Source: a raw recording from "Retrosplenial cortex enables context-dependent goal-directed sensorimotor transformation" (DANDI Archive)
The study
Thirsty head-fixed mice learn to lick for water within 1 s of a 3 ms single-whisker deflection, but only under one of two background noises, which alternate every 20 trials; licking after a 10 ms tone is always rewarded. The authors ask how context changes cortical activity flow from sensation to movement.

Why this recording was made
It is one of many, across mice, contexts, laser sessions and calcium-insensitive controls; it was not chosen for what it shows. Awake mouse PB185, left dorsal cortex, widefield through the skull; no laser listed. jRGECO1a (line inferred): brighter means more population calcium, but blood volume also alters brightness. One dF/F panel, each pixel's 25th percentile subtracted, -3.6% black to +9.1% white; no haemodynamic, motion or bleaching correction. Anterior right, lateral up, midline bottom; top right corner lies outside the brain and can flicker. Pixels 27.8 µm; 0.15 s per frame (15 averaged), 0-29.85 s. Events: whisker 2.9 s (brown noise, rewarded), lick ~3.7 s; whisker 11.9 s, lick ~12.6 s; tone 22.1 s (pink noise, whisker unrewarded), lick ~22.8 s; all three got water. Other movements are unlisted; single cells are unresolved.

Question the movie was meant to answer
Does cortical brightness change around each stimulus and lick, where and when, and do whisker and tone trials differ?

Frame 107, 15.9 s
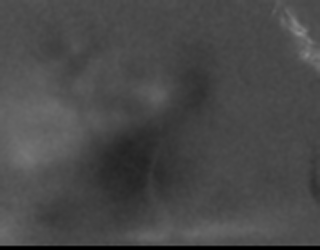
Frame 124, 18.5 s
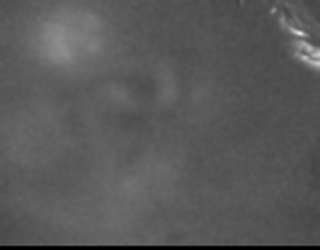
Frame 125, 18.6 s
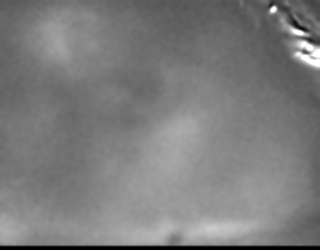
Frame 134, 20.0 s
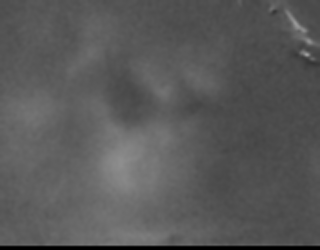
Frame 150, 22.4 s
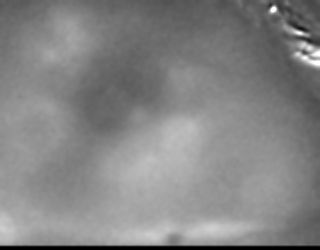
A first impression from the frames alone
The 'spontaneous' 18.6 s burst falls in the interval where the background noise must have changed. Seen: the posterolateral patch is active at 17.6 s, visible at 17.9 s and strong at 18.5-18.8 s. It lies close to the focus that answers the tone. Frontal, midline and medial-central cortex then jump together at 18.6 s, with no listed event. From the background: the first whisker trial was in brown noise, the lick to the second touch was also rewarded, and the tone trial was in pink noise. The switch from brown to pink should therefore lie between about 12.6 and 22.1 s, which the notes never considered. Inference: the burst may be an orienting, arousal or movement response to the change of context, with auditory cortex engaged first. If so, the notes' main example of an activation needing no event would lose force, and the movie would contain a single context-transition response. Caution: the same patch also flares at 7.7 and 15.3 s, and the switch time is not listed.

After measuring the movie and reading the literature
Unlisted cortical burst: movement, perhaps a noise switch
Once between two trials, with no listed event, much of a mouse's cortex brightened for about a second in the same pattern as when it licks, just as something moved at the picture's edge; whether the background noise changed at that moment cannot be told from these files.

The deciding tests could not be run: the switch time, lick sensor and face video are not in these files, and 0 of 5 other movies opened contain a switch.

What is seen is one event. At 18.6 s, between the second whisker trial and the tone trial, much of this mouse's left dorsal cortex brightened within one frame, the largest such rise in the movie. Medial-central, frontal and midline cortex rose together and fell by about 20 s. The map is that of a lick trial: r is 0.94 with the second whisker trial, against at most 0.76 in 31 windows away from events.

The reader's deduction that the noise switched somewhere in this gap is sound: water after the second touch implies brown noise, and the tone came in pink noise.

Two measurements bear on cause. Edge flicker, a crude movement signal, jumps at 18.6 s and is quiet for the preceding second. All 4 lick-like bursts in the movie have it, though 4 of 8 edge episodes begin without a burst. The auditory patch is not a continuous lead. A flare at 17.55-17.7 s fades by 18.3 s, and another appears at 18.45 s, one frame before the burst, between the tone's two foci. Of 5 non-tone flares, 3 precede no burst.

Some results go against my preferred reading. With one fixed criterion, none of four other movies contains an unlisted lick-like burst, and the same mouse in unchanged noise shows no non-tone flare. I therefore cannot show that such bouts are common, and the switch remains a serious candidate. Nor does the pattern prove licking: a tone without a lick response gave a similar map (r 0.85), while in the laser movie a rewarded tone lick did not (0.09, laser on auditory cortex).

Blood or motion alone is unlikely, since the tdTomato mouse gives no lick-like burst even at its rewarded lick, but no correction was applied. Averaging 15 raw frames means the one-frame lead has uncertain length.

The source paper already reports auditory activation within 100 ms of a context transition, with slightly stronger retrosplenial activity from rewarded to unrewarded, in Figure 3-figure supplement 5A (figure not viewable). If the switch was near 18.4 s, the early part would be a single-trial instance of that. Only a second-long, movement-accompanied burst would be new. Widespread movement-linked activity and sound-evoked movements are known.

I put an unrelated movement or arousal bout at about 60%, a switch near 18.4 s at about 30%. The reader is right that the burst should not be called event-free; it cannot be called a context response either.

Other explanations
1) Noise switch near 18.4 s, auditory activation then orienting/movement: about 30%. FOR: the switch must fall in this 9.5 s gap; the 18.6 s burst is the only unlisted lick-like burst found in 5 movies; an auditory-shaped flare leads by one frame; the paper reports auditory activation within 100 ms of transitions and slightly stronger RSC for rewarded-to-unrewarded, the direction expected here. AGAINST: flares at 7.5, 12.75 and 15.3 s had no burst; those at 12.75 and 15.3 s are also candidate switch times; 28-29% of frames have a flare above 0.4-0.5 in the preceding 1.2 s, though these frames are clustered and come from this movie only.
2) Switch near 17.5 s with the burst 1 s later (the reader's version): about 5%. AGAINST: patch back to 0.04 at 18.3 s; reported response is within 100 ms.
3) Blood or motion artefact alone: about 5%. The tdTomato mouse swings 2-4%, fairly uniformly, but gives 0 lick-like bursts, including at its rewarded lick. Fine vessel detail does change with the burst, so contamination is likely.

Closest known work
Nearest: PMC13313688 (source; passages opened): same task; averaged auditory activation within 100 ms of switches, RSC slightly stronger for W+ to W-. Left as new, if the switch was here at all: only a lick-like, second-long, movement-accompanied burst, n = 1. PMC8324299 (passages opened): widespread dorsal cortical widefield activity tied to movement; differs in a visual wheel task. PMC8285666 (passages opened): whisker-licking task, widespread delay activity largely attributed to movement; no noise switch. PMC9905016 (passages opened): sounds evoke stereotyped uninstructed movements and non-auditory cortical activity; naturalistic sounds, electrophysiology. PMC13326863 (opening read): whisking bouts occur spontaneously and after tones, and some auditory cortex neurons are modulated; no context switch. PMC13346651 (passages opened): a brief auditory context cue evokes whisking and A1 excitation; brief cue, not continuous noise.

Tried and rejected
Sustained auditory engagement over 1 s: rejected, amplitude 0.04 at 18.3 s. Exact tone-focus match at 18.45 s: only partial. Duplicate frames or saturation: not the cause. Lick-like topography as proof of licking: rejected. My earlier claim that similar unlisted bursts occur in another mouse: withdrawn, they fail the fixed criterion. Non-tone flares as common in this mouse: narrowed, 5 in this movie but 0 in the same mouse's other unlasered movie. Searches for cortical responses to switches of continuous noise found nothing closer than the source paper. 
Processing: the constant percentile subtraction and display stretch cannot create a one-off burst. Averaging 15 raw frames limits timing: the 'one-frame lead' could be much shorter than 0.15 s or up to about 0.3 s. Missing haemodynamic and motion correction could alter size and fine detail. The excerpt was cut continuously, so no splice is expected.

